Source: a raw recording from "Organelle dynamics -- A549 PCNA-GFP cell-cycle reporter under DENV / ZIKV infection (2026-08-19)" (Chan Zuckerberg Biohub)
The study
Live A549 human lung adenocarcinoma cells, endogenously tagged with PCNA-GFP, were left uninfected (well B2) or infected with Dengue (B3) or Zika virus (B4) at MOI 5, with 25 fields filmed per condition and 70,000 cells seeded per well. Imaging was in 3D on the mantis label-free and light-sheet microscope.

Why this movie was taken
It is one Zika field (well B4) of a collection made to follow a cell-cycle reporter with and without infection; it was not chosen for what it shows and may be uneventful. Left panel: PCNA fluorescence (white), which marks DNA replication foci in S phase. Right panel: label-free phase of the same field, one plane. 67 frames, 30 min apart, from 5 h to 38 h after infection; 0.227 µm per pixel. Fluorescence is a projection that may not span the whole cell depth, shown at gamma 0.55 with fixed contrast; the brightest parts can saturate. Bleaching, drift and focus are uncorrected. No channel shows which cells are infected. Fields of one well may overlap, so they are not independent replicates.

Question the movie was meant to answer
How do the PCNA signal, cell-cycle behaviour and appearance of cells in a Zika-exposed well change over time, if at all, and how do they compare with the uninfected and Dengue wells?

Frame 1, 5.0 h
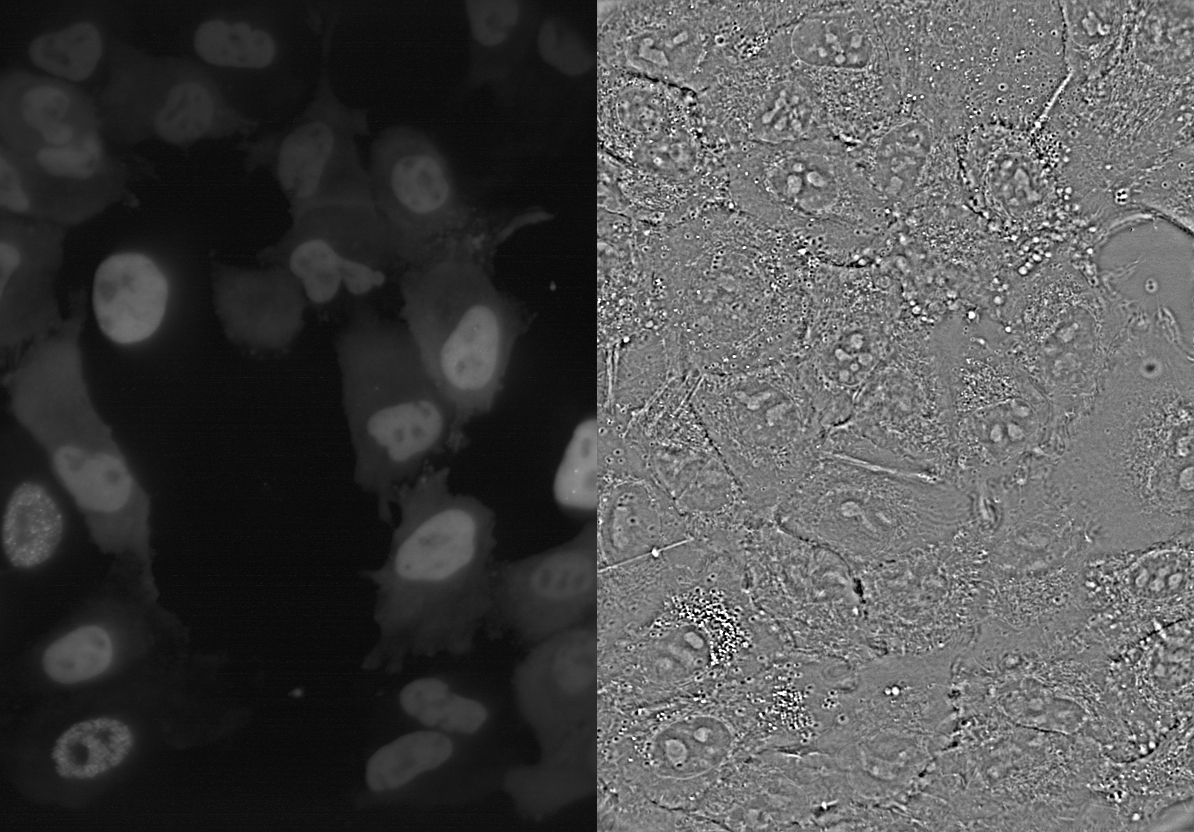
These are A549 lung epithelial cells spread as a nearly continuous sheet, and their tagged PCNA shows where each one is in its cycle. PCNA is the ring-shaped clamp that holds polymerases on DNA. It is diffuse in the nucleus in G1 and G2, and gathers at replication sites in S phase.

Two nuclei on one side of the field are replicating DNA, since their PCNA is packed into many foci. A bright nucleus at the opposite edge holds only a few spots, possibly late S phase. Most others are diffuse with dark nucleolar gaps, so G1 and G2 cannot be told apart from one frame. The cells are therefore unsynchronised. Several also show PCNA in the cytoplasm, and one nucleus is lobed with a bleb-like extension. Phase reveals nucleated cells where fluorescence is almost black, so the reporter is absent or very weak in part of the population.

Zika is known to copy its RNA in the cytoplasm on remodelled ER, without needing host DNA replication, yet infection can disturb the cycle or kill cells. At 5 h the cells remain flat and attached, with intact nucleoli and granular cytoplasm, probably including lipid droplets and other vesicles. No clear cytopathic effect is visible, which does not exclude early infection.

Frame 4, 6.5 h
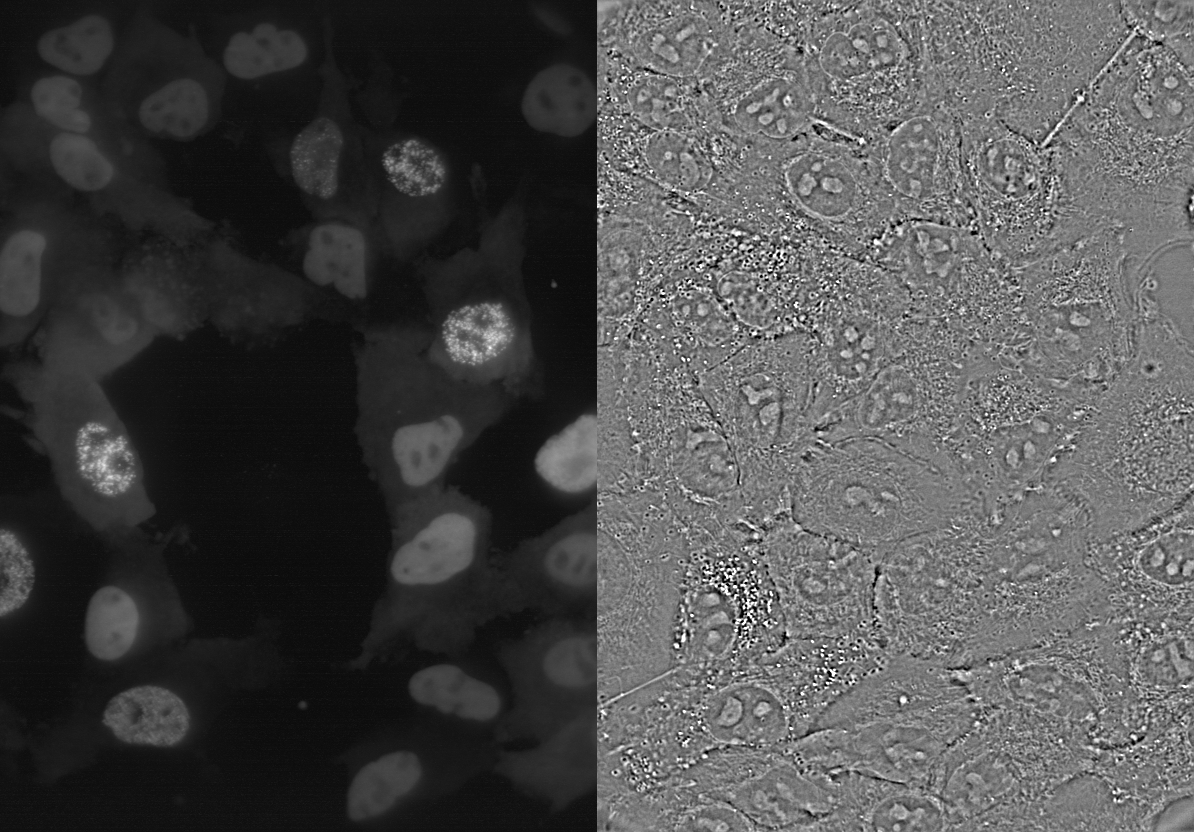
Cells in this Zika-exposed well are still entering S phase and completing mitosis. Four nuclei that were diffuse at 5 h have gathered PCNA into foci: one by 5.5 h, a second by 6 h together with a third whose first foci are still faint, and a fourth by 6.5 h. The abrupt switch across each whole nucleus fits replication origins firing and clamps loading at many forks, so these cells were probably in G1. DNA repair can also recruit PCNA, but is a less likely cause of this pattern. The already replicating lower nucleus enlarges while its foci become finer, so its S phase continues.

The large bright diffuse nucleus was in G2: by 5.5 h its cell has rounded and PCNA has spread through it, as expected after nuclear envelope breakdown. By 6 h it has cleaved into two bodies, and by 6.5 h two adjacent nuclei lie in flattened cytoplasm, its daughters, with little PCNA yet concentrated in them.

The lobed nucleus has become compact, so its earlier shape was reversible deformation rather than fragmentation. Neither arrest nor cell death is evident, though infection of individual cells remains unknown.

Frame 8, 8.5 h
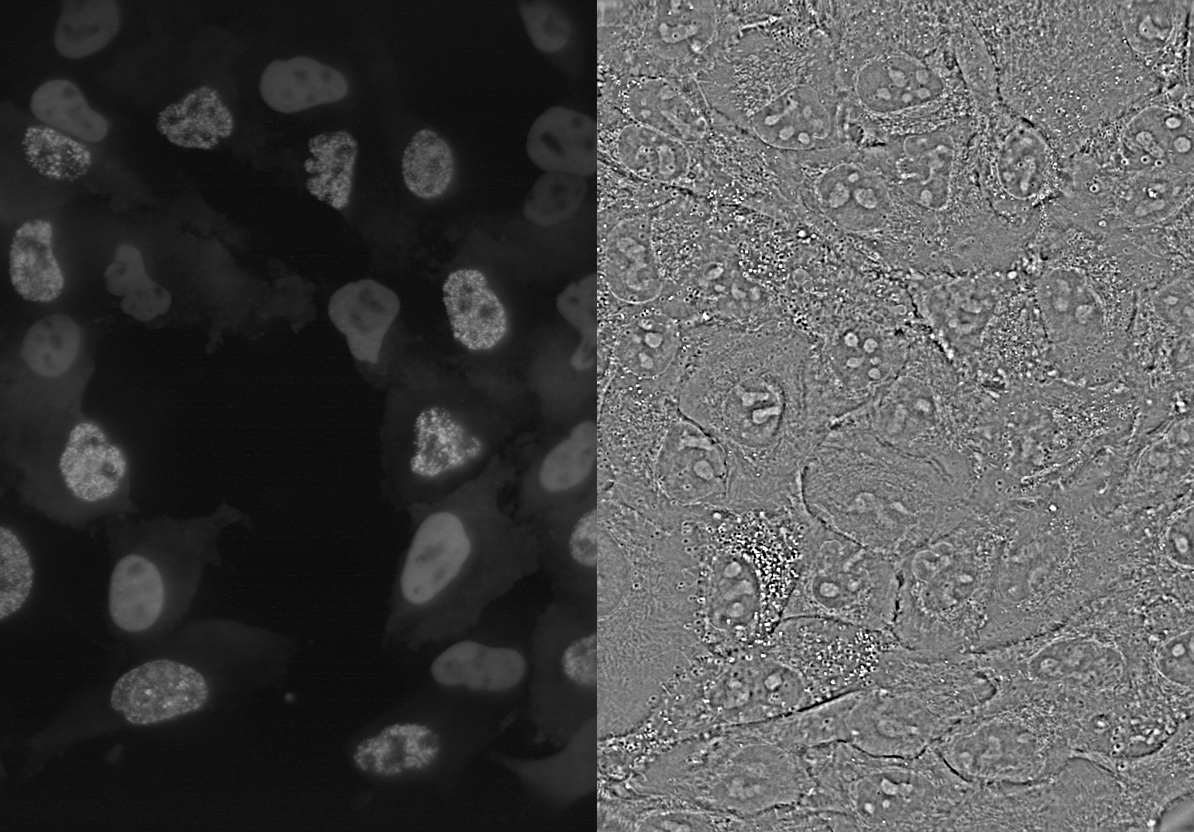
More cells are passing from G1 into S phase, and another mitosis finishes. PCNA gathers into foci in the lower-edge, left-edge and upper nuclei by 7.5 h, and in one of the upper-left pair, a bright nucleus near the field centre and two right-edge nuclei by 8 h. The central nucleus was among the brighter diffuse ones, so brightness alone does not identify G2. So many entries in about two hours may reflect partial synchrony after plating or a medium change.

In nuclei already replicating, coarse clusters give way to finer, more even foci as different chromatin regions fire.

The bright cell at the right edge, smooth and without nucleoli at 6.5 h, spreads PCNA through a blebbing cell body at 7 h. Two nuclei follow by 7.5–8 h, so the blebbing fits division rather than apoptosis. The earlier daughters have regained some nuclear PCNA, consistent with import into re-formed G1 nuclei. Neither arrest nor a cytopathic effect is evident.

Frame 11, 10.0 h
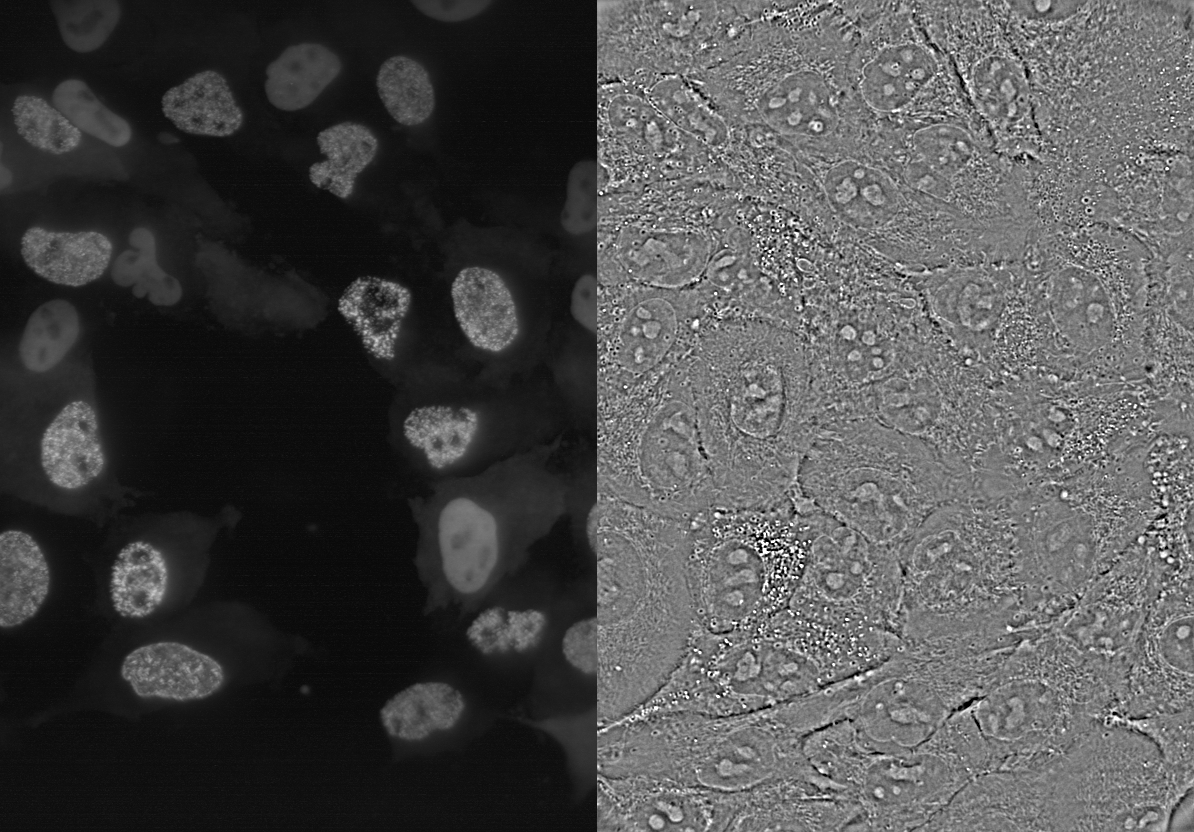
Three more cells begin DNA replication, so S-phase entry continues in this Zika-exposed well. PCNA is still diffuse in two lower nuclei at 8.5 h but lies in foci by 9 h. The central nucleus stays diffuse through 9.5 h and switches by 10 h, its dim background between foci fitting recruitment of the soluble pool onto chromatin. In the lower-left cell, sparse coarse foci become more numerous within an hour, probably as more origins fire. This cell's cytoplasm is packed with vesicles or droplets beside the nucleus, so that load does not prevent S-phase entry; nothing here ties it to virus.

The large lower nucleus, already replicating, now has fine foci plus a PCNA-rich rim, which fits mid-S replication of peripheral chromatin. The bright oval nucleus to the right stays diffuse, in G1 or G2. A dim upper-left nucleus becomes more deeply lobed without foci, but its cause is unclear. No new mitosis or obvious death is seen.

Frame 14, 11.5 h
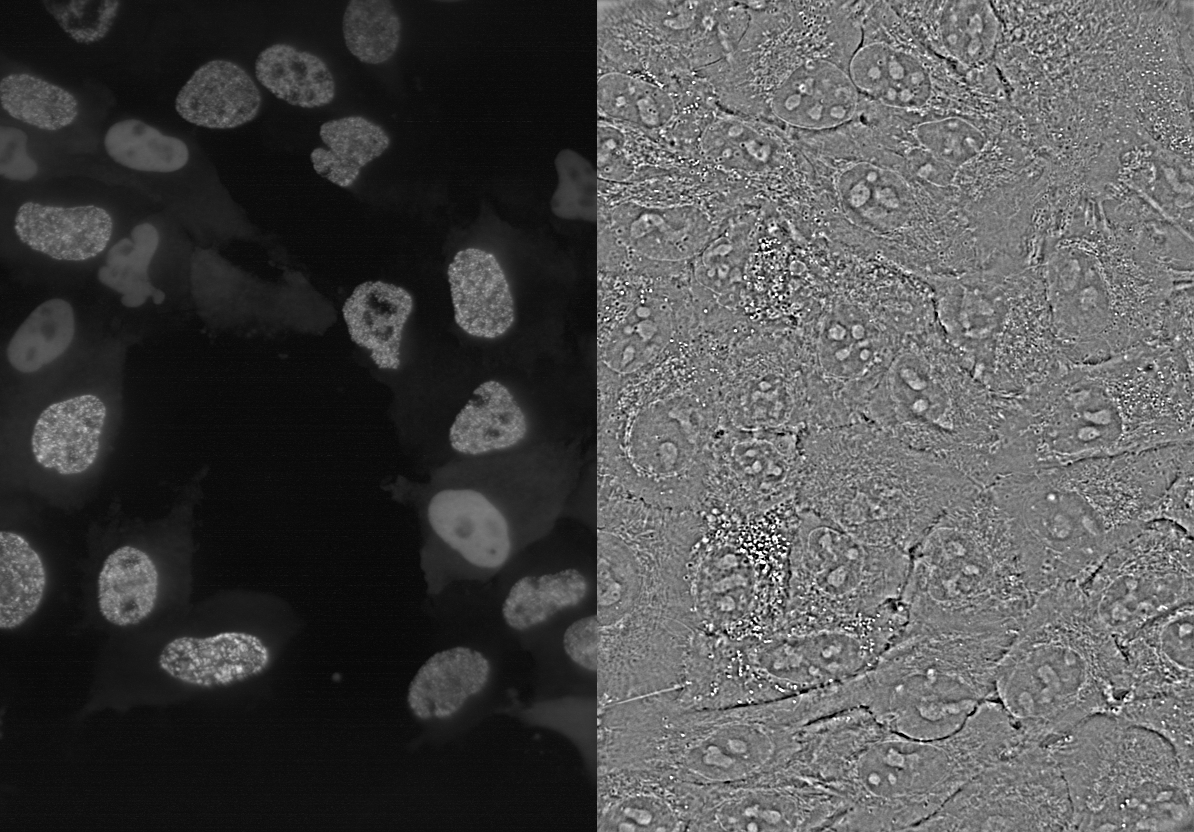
A cell without detectable PCNA-GFP divides, showing that division is not confined to cells the reporter can follow. Flat at 10 h, it has rounded by 10.5 h with a bar of chromosomes across its middle, a metaphase plate, while retraction fibres still tie it to the substrate. It has re-spread by 11 h, and two small nuclei lie in its place by 11.5 h. Aligning and separating its chromosomes within about an hour argues against a mitotic block in this cell, whose infection status is unknown.

Two more cells enter S phase: diffuse PCNA in an upper nucleus gathers into foci by 10.5 h, and in one at the top edge by 11 h. The large lower nucleus, replicating since 5 h, exchanges fine foci for fewer, larger, brighter ones by 11.5 h, fitting a move from mid to later S phase as heterochromatin replicates. Its vesicle-laden neighbour and the central nucleus instead shift from coarse to finer foci, probably as more origins fire. The bright oval nucleus remains diffuse, and no death is evident.

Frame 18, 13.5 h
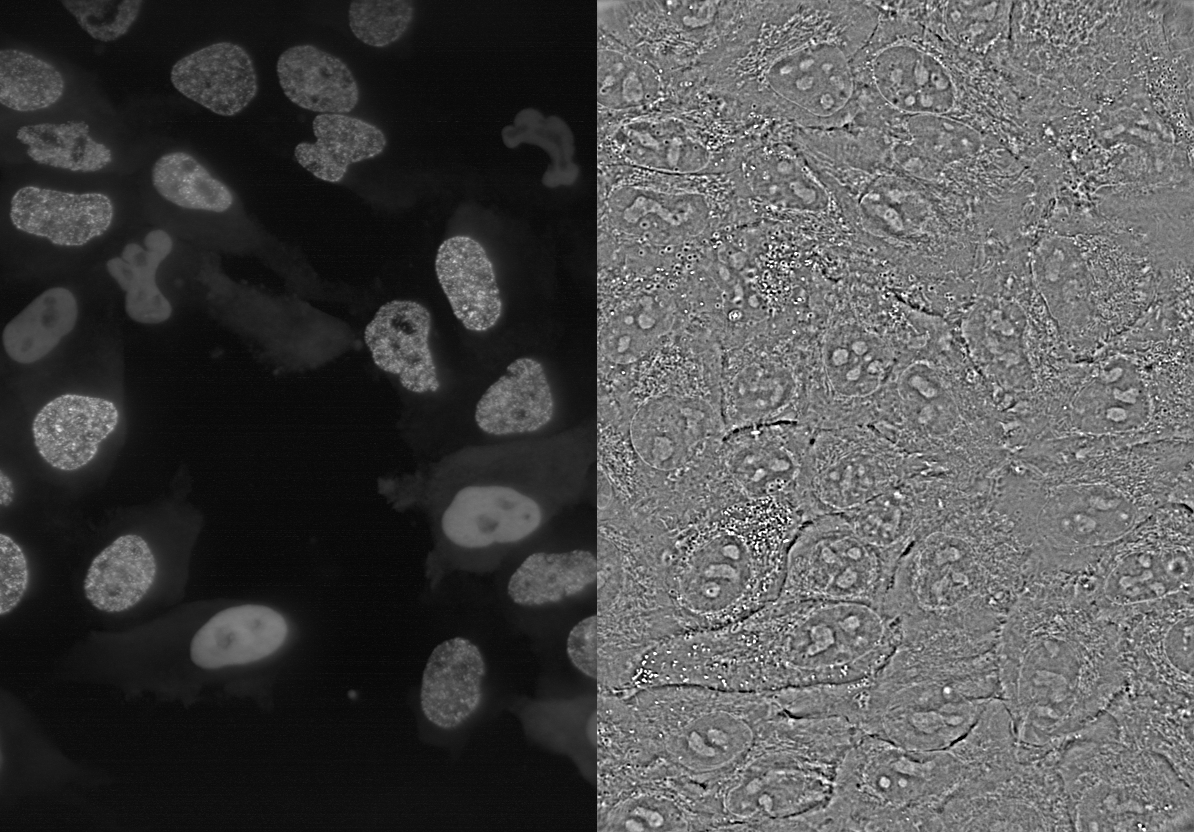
The large lower cell finishes copying its genome and enters G2. At 12 h its PCNA sits in big, intense clusters, fitting late-replicating heterochromatin. By 12.5 h only scattered bright foci remain over a rising diffuse background, by 13 h a few specks, and by 13.5 h none. As the last forks finish, clamps are unloaded (in human cells mainly by ATAD5 [PMC6546911]) and rejoin the soluble nuclear pool. This cell was replicating at 5 h, so its S phase lasted at least about 7.5–8 h, with no sign of a late-S block.

S-phase entry continues: a left-edge nucleus gathers foci by 12.5 h, and the bright upper-left nucleus by 13.5 h. Near the field centre, a cell with almost no reporter is rounded at 12 h and flat by 12.5 h, with two small neighbouring nuclei, probably daughters, so it divided quickly.

Two dim diffuse nuclei, one upper left and one near the upper right edge, become more lobed, the right one bending into an arch. Their cause is unclear; squeezing by neighbours, migration or infection could contribute.

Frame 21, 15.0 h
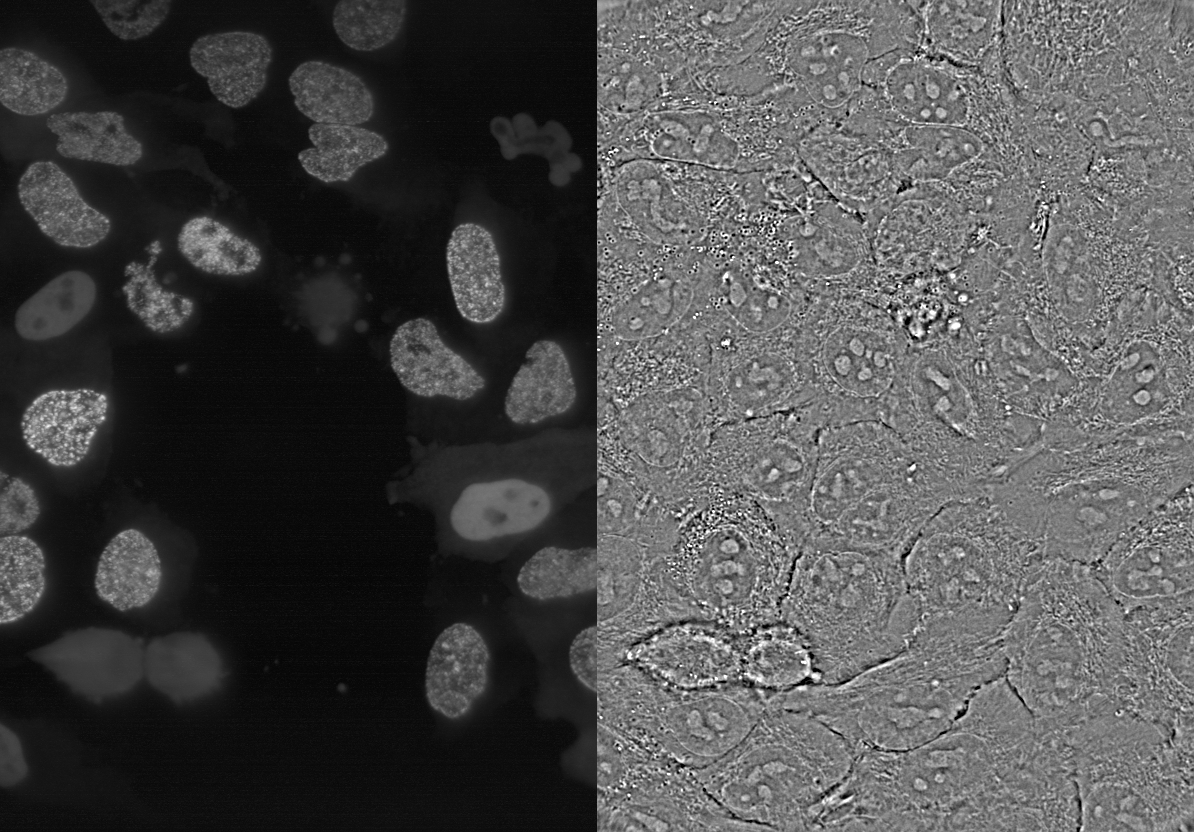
The large lower cell divides, and the first probable death appears. That cell lost its last replication foci by about 13.5 h and still has nuclear PCNA at 14 h. By 14.5 h it has rounded, with PCNA released throughout, and by 15 h cleavage has made two joined daughters. Its G2 thus lasted only about 0.5–1.5 h, so no G2 arrest held it. A reporter-negative cell above the field centre divides too: at 14.5 h it has drawn in, with condensed chromosomes in place of its nucleus, and it re-spreads by 15 h.

Just below it, a dim cell pulls in its elongated body and blebs at 14 h, becomes a compact sphere by 14.5 h, and is ringed by separate vesicles at 15 h while phase shows coarse granules. This fits apoptosis, since no daughters follow. Zika can kill cells, but background death is equally possible.

The upper-left lobed nucleus, now bent into a horseshoe, gains faint foci at 14 h and many by 14.5 h, so it was in G1 and its distortion does not prevent replication. The lobed nucleus near the upper right edge stays diffuse.

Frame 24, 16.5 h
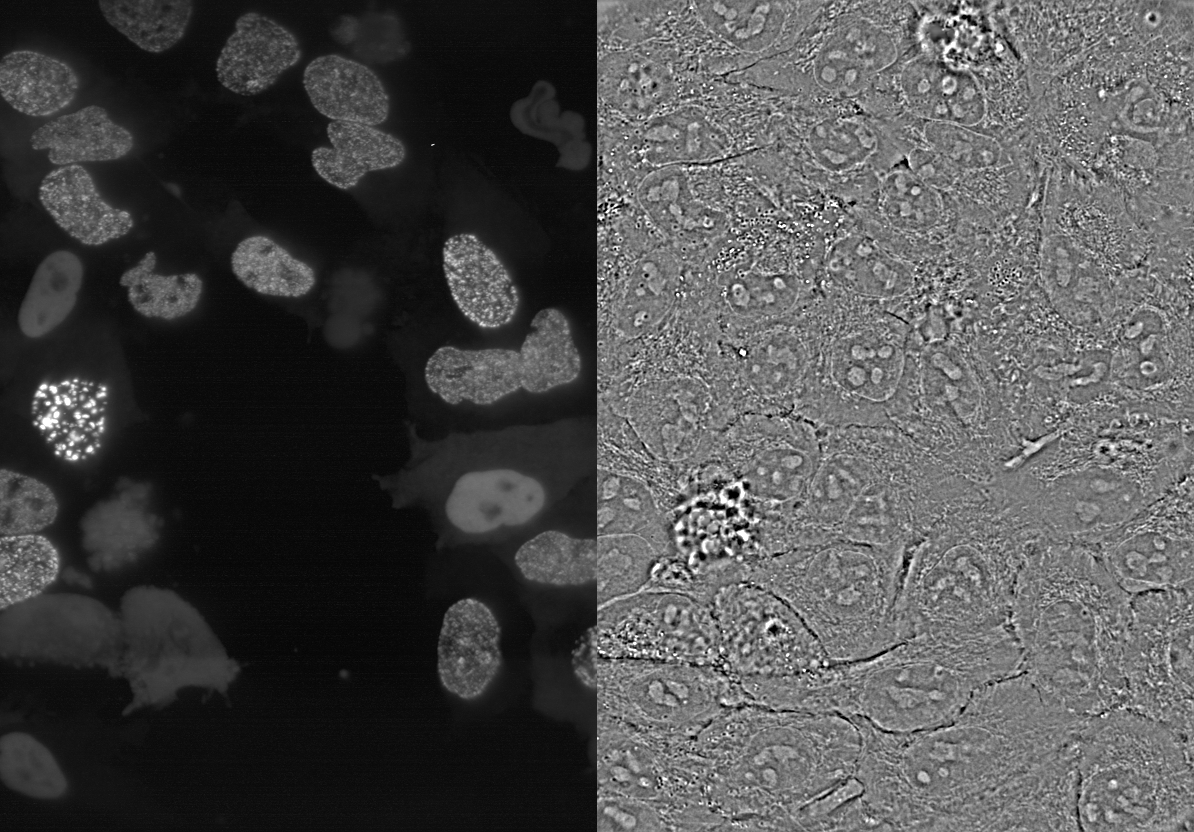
Two more cells die, so three have now died within about 2.5 h. The vesicle-laden lower-left cell, replicating since about 9 h, was still flat with PCNA foci at 15 h. By 15.5 h its nucleus has shrunk, its foci have blurred and its body is a ball of blebs; by 16 h PCNA has leaked through the body around a few bright remnants, and by 16.5 h it is dispersed. Condensation before nuclear breakdown, with no daughters, fits apoptosis from S phase. A top-edge cell blebs and loses its defined nucleus over the same period. Zika-induced death is plausible, but replication stress, light damage or background loss could also explain it.

Neighbours continue cycling: the left-edge nucleus gathers PCNA into fewer, larger, very bright clusters, fitting late replication of heterochromatin. The new daughters re-spread, but their PCNA remains dispersed about 1.5 h after cleavage, so nuclear re-import is not yet evident.

